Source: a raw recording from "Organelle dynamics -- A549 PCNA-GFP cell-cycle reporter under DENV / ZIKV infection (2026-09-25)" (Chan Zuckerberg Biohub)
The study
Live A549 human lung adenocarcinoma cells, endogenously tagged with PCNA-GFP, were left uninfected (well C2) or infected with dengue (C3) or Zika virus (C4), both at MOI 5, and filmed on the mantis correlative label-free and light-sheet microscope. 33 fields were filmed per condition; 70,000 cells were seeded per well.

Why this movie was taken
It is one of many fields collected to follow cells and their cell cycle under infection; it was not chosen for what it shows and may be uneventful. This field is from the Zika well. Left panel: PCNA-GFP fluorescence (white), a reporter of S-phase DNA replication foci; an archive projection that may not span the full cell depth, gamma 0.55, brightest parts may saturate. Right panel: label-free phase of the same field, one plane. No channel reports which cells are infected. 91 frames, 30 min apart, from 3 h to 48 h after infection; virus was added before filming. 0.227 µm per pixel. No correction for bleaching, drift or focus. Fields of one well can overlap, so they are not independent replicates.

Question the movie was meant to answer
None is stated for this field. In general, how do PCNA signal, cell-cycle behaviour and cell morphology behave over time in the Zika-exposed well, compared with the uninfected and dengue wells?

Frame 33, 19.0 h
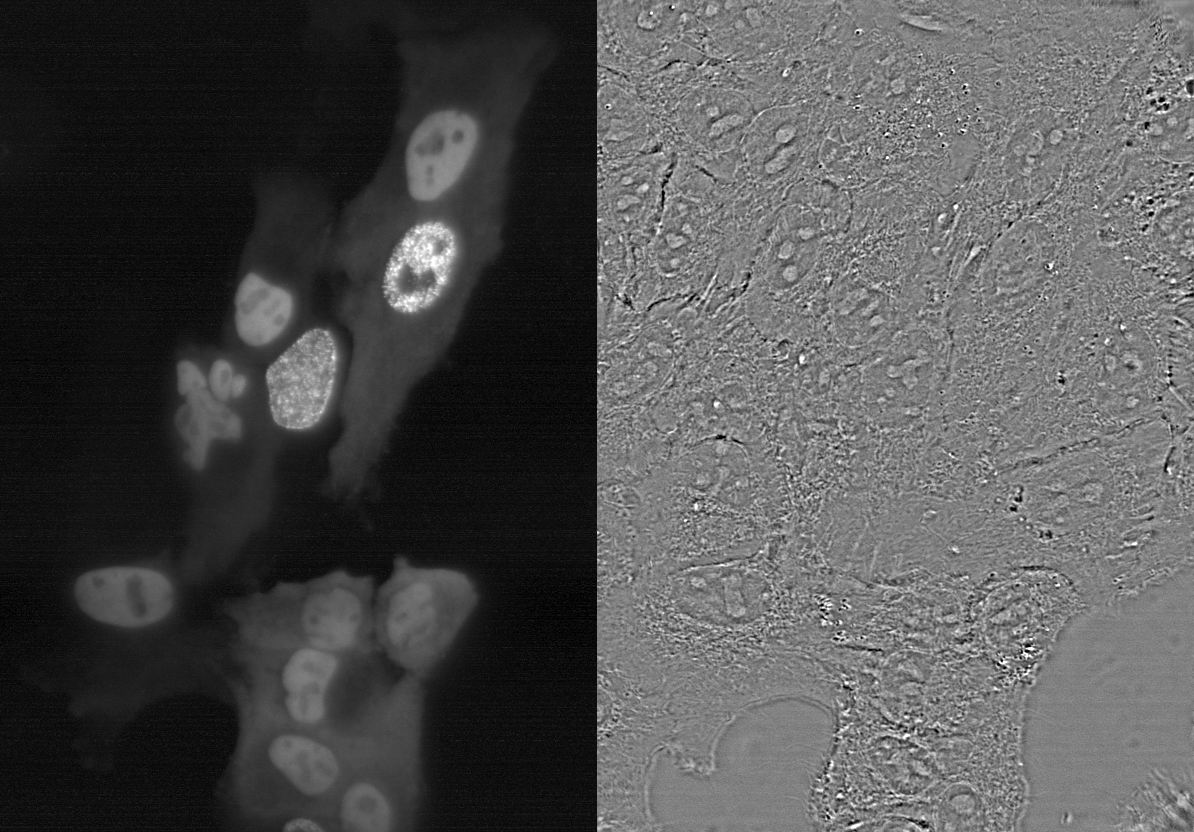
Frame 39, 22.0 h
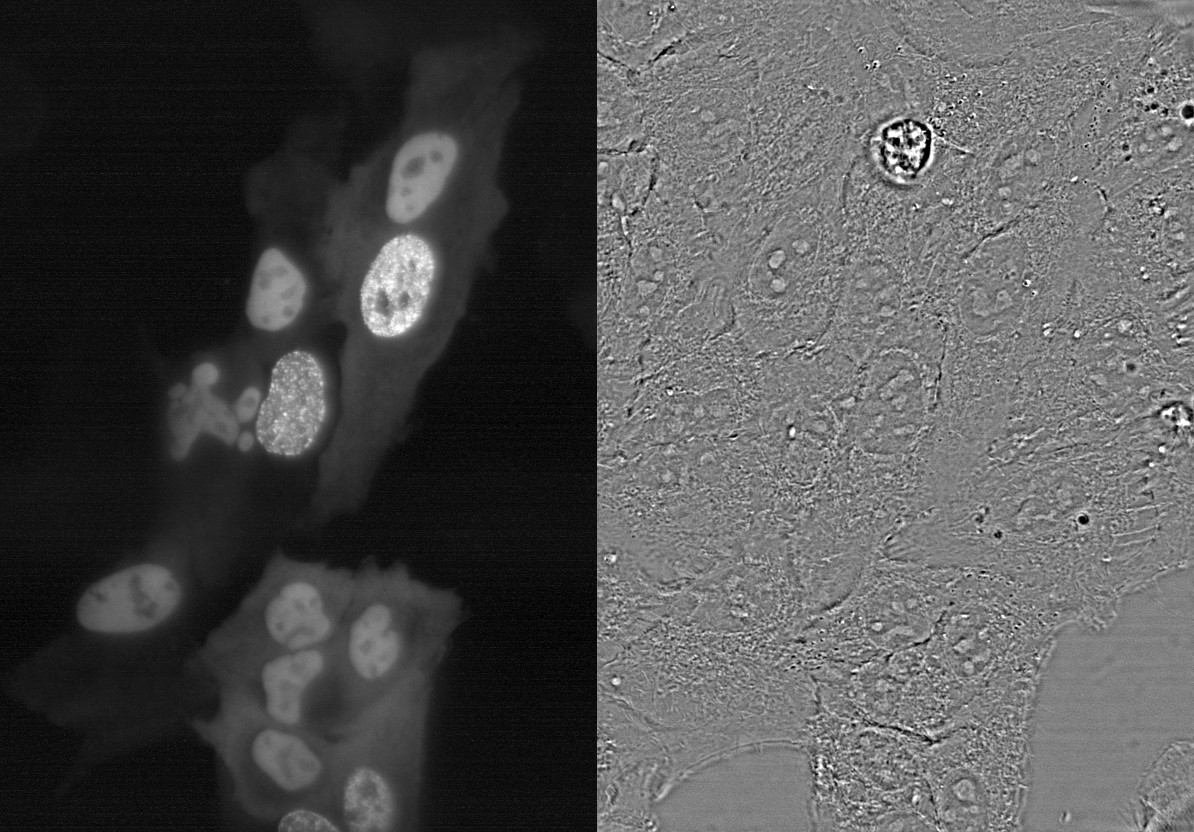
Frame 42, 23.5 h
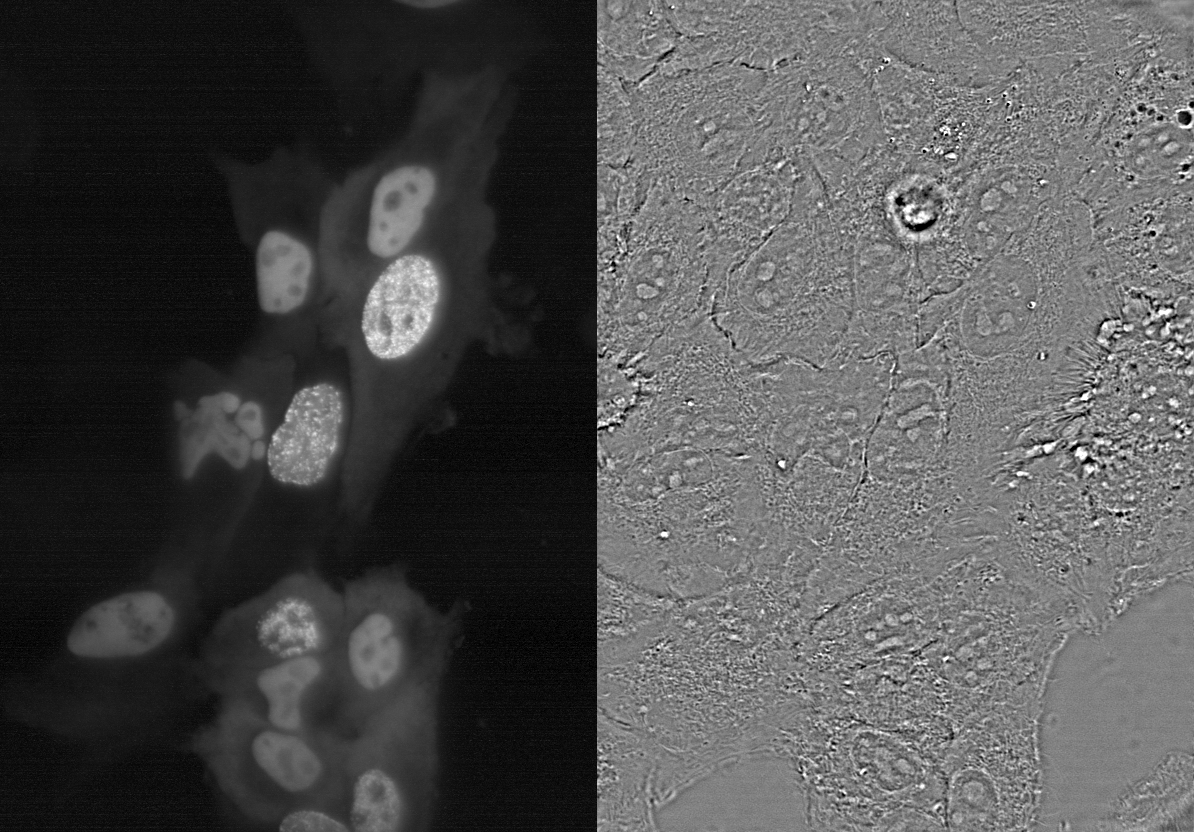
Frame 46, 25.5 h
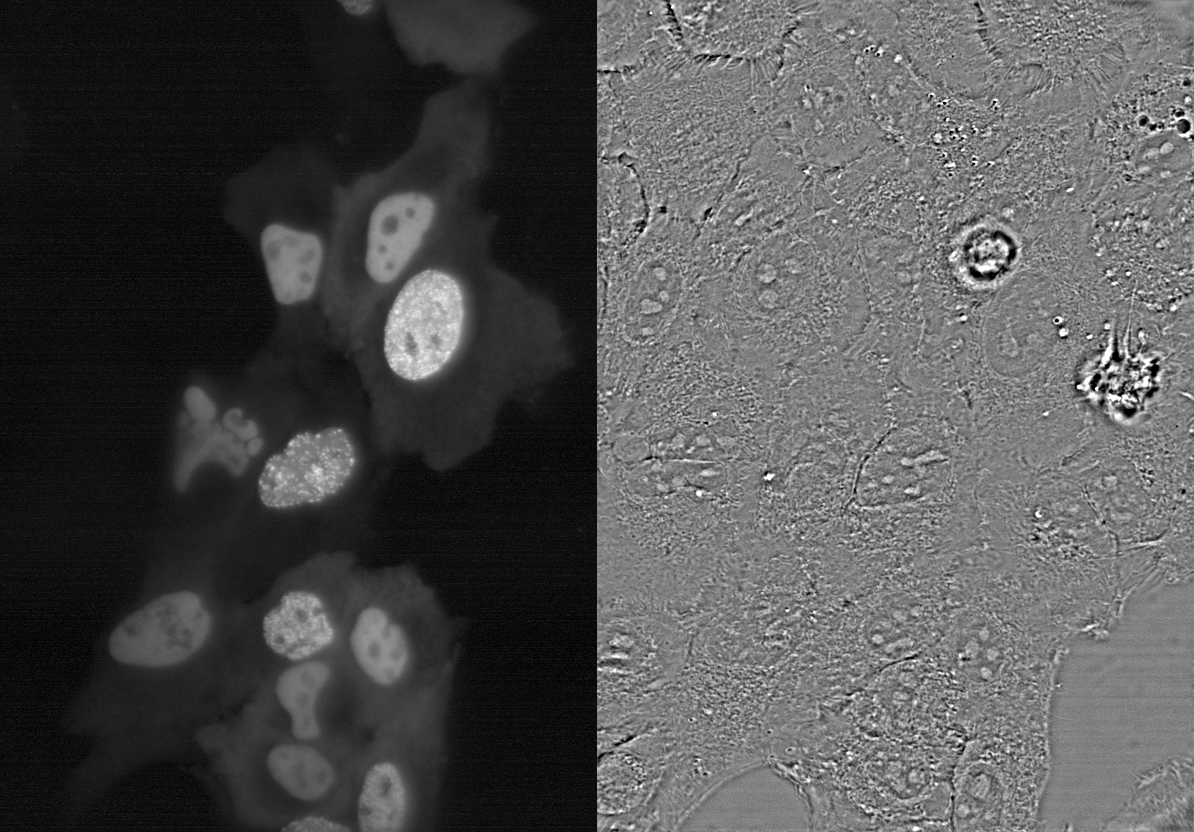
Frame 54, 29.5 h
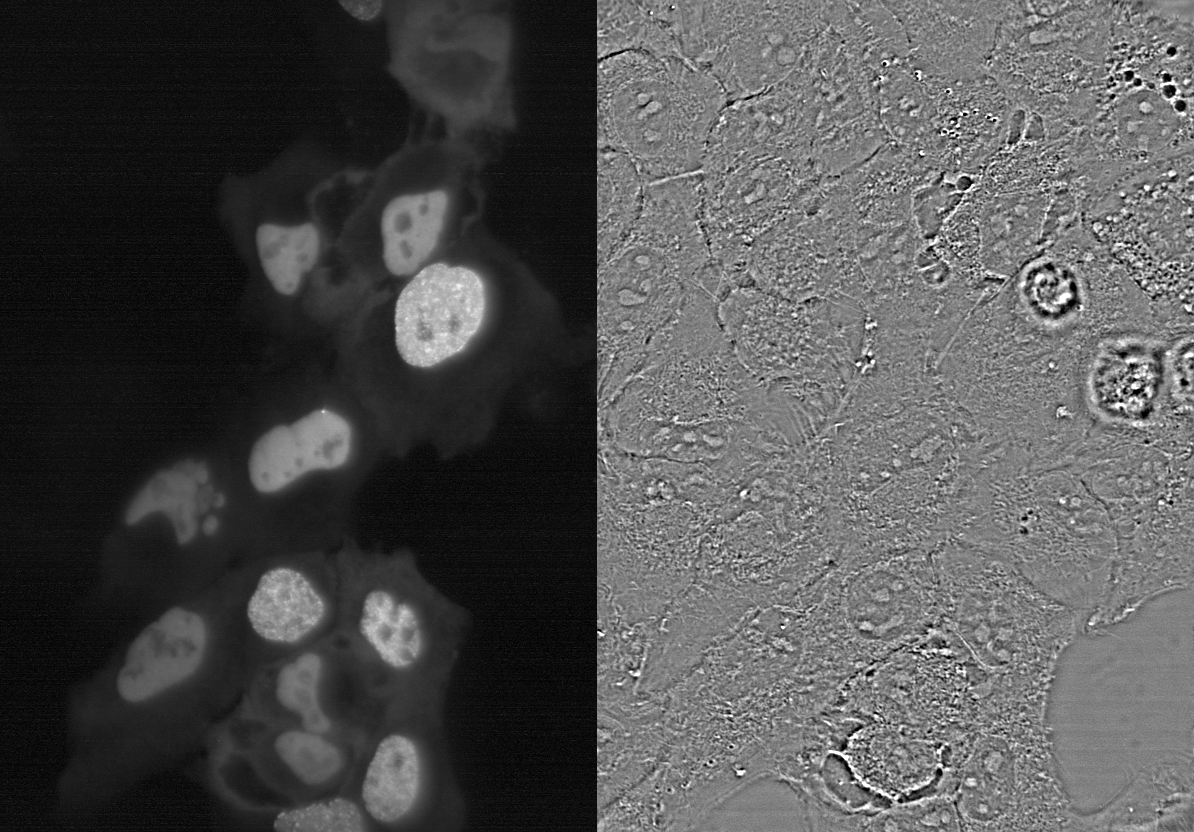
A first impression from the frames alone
Nuclei entering S from 18 h onward lose PCNA foci without a seen clustered late-S stage, unlike earlier S phases. Seen: the two nuclei already in S at 3 h, and the one entering at about 9.5 h, all pass through a few bright, separate late-S PCNA clusters (6.5, 14.5 and 27 h) before turning diffuse. The four nuclei seen to enter S at about 18, 21, 22.5 and 28.5 h are not seen to do this. Their foci fade to fine grain or patchiness (large nucleus near-diffuse by about 37 h; 21 h entrant smooth at 35 h; 28.5 h entrant still patchy before collapse at 44 h), or vanish within one interval just before death (22.5 h entrant at 39 h). Exception: a lower-edge nucleus of unknown S-entry time shows late clusters and exits S by 35 h. Established: late-S heterochromatin normally gives few, large foci. Inference: replication begun later in infection may slow, stall or be aborted. Nucleotide depletion, checkpoint signalling or crowding could also do this, and bleaching or focus change could lower contrast. The individual fades are in the notes; the link to time of S entry is the new point.

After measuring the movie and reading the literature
Late S-phase entrants fade in Zika well
In the Zika well, 6 of 7 cells that began copying their DNA 18 hours or more after virus addition lacked the usual late rise of bright replication clusters, whereas 6 of 6 uninfected cells starting at similar times showed it (one only weakly); whether the virus causes this was not tested.

The tests that would show cause, namely viral antigen, EdU, z-stacks, replicate wells and the dengue well, were not available or not run. What follows is a pattern in seven cells, not a demonstrated effect of Zika.

A cell copying its DNA shows a fixed sequence of PCNA patterns: fine foci early, an even grain in mid-S, then large bright clusters before abrupt dispersal (established; PMC3447815, abstract). The first reader noted that nuclei entering S from 18 h onward seem to miss the clusters.

The pixels support this for the main movie. Focus contrast normally makes a U, rising late to about 0.23-0.35 before a sudden fall. Early S phases in this field do so. The four late entrants do not: late-to-mid ratios are 1.00-1.13, though the 21 h entrant's trace is incomplete and it rests mainly on the images. The large nucleus fades over 14 h and stays diffuse to 48 h. The 22.5 h entrant keeps weak specks until 38.5 h, is diffuse at 39 h and collapses at 39.5 h.

Elsewhere the result is mixed. In Zika field 0226 two of two late entrants lack the rise, one with dim sparse spots before exit. In field 0247 a 31.5 h entrant is fully normal. Field 0170 had none to score. That makes 6 of 7, against 5 of 5 earlier Zika-well S phases with a rise, and 6 of 6 late uninfected ones, of which one very large nucleus rises weakly. At matched age the affected cells measured read 0.71-0.89 and uninfected cells 1.19-1.74. Removing the incomplete trace and one sister leaves 4 of 5 against 0 of 6, which is not significant if the weak control is counted as affected.

Several measurements temper the reading. Absolute focus amplitude falls clearly only in the large nucleus; elsewhere the finding is a missing rise. Four of six affected cells die by 48 h. Late clusters still form in this well at 27-44 h in three nuclei. Projection and focus cannot be wholly excluded: three affected nuclei are less sharp, although a neighbour in the same frames is brightly clustered.

The leading inference, about 35%, is infection-associated impairment of S-phase progression; decline before death is almost as likely (30%). Drug-stalled forks release PCNA (PMC11765805), and SARS-CoV-2 impairs S phase through low dNTPs (PMC10104783). The record reports nothing of this. Impaired S phase under RNA viruses is known; what is left as new is the live PCNA pattern tied to entry time. Scoring all 33 fields per well with antigen and EdU endpoints would decide it.

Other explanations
1. General decline of sick cells before death (about 30%). For: 4 of 6 affected cells die (35.5, 39.5, 44 and 48 h). Against: low contrast begins hours before collapse; the large nucleus survives.
2. Natural variation, large or polyploid nuclei, lineage or chance (about 15%). For: the weak large control; sisters in the sample. Against: other affected nuclei are ordinary in size at entry (2,300-3,300 px) and a 6,500 px nucleus in 0247 has strong clusters.
3. Well or crowding effect not due to virus (about 10%): one well per condition. Not testable here.
4. Projection, focus or processing (about 10%): the projection may miss or blur foci in thick nuclei. Against: same processing in controls, steady sharpness in three nuclei, a bright-clustered neighbour in the same frames (0.16-0.23 vs 0.07-0.08, frames 57-61). Three affected nuclei are less sharp, so not excluded for them.
5. Censoring alone (small): controls begin to rise 7-10 h after entry and affected cells were followed 14.5-30 h, but a slowed S phase cut off by death could look the same for the 22.5 and 28.5 h entrants.

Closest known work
Nearest opened: PMC10104783 (passages read): SARS-CoV-2 lowers CHK1 and dNTPs; infected cells accumulate in S with more BrdU-negative S cells. Same: an RNA virus impairing S-phase progression. Differs: other virus, fixed/flow populations. Left as new: the live, per-cell PCNA pattern and its link to time of S entry in a Zika well.
PMC11765805 (passages read): hydroxyurea makes PCNA foci dissolve into the diffuse pool. Same: focus loss when forks stall. Differs: drug, minutes, no virus.
PMC9093132 (passages read): Zika in neural progenitors gives DNA damage without Chk1/Chk2 activation, and unscheduled mitosis. Same virus; no S-stage imaging in the passages read.
PMC9235186 (abstract only): duck hepatitis A virus raises the S-phase fraction.
PMC3447815 (abstract only): live endogenous PCNA separates early, mid and late S; the normal sequence.
PMC9606669 (abstract only): Zika, DNA breaks and DNA-PKcs.
From memory, untested: a 2019 report of Zika DNA damage response and S-phase arrest in neural progenitors; not returned by the searches.

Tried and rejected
Field-wide defocus (neighbours sharp in the same frames) and bleaching (contrast is normalised; some non-S nuclei do dim). Late stage hidden between the supplied stills (all 30-min frames measured; frame-by-frame sheets viewed for three nuclei); a stage shorter than 30 min or out of the projection is not excluded. A strict clock rule (rejected by the 0247 entrant). Total absence of late foci (rejected: weak spots in the 24.5 h entrant of 0226 and the 22.5 h entrant of the main movie). Loss of absolute focus signal as a general feature (clear only in the large nucleus). Automatic tracks had swaps and fragmented lobed nuclei; only hand-picked frame ranges were tabulated. Folders other8 and other9 were on disk but not opened by me and were not used.

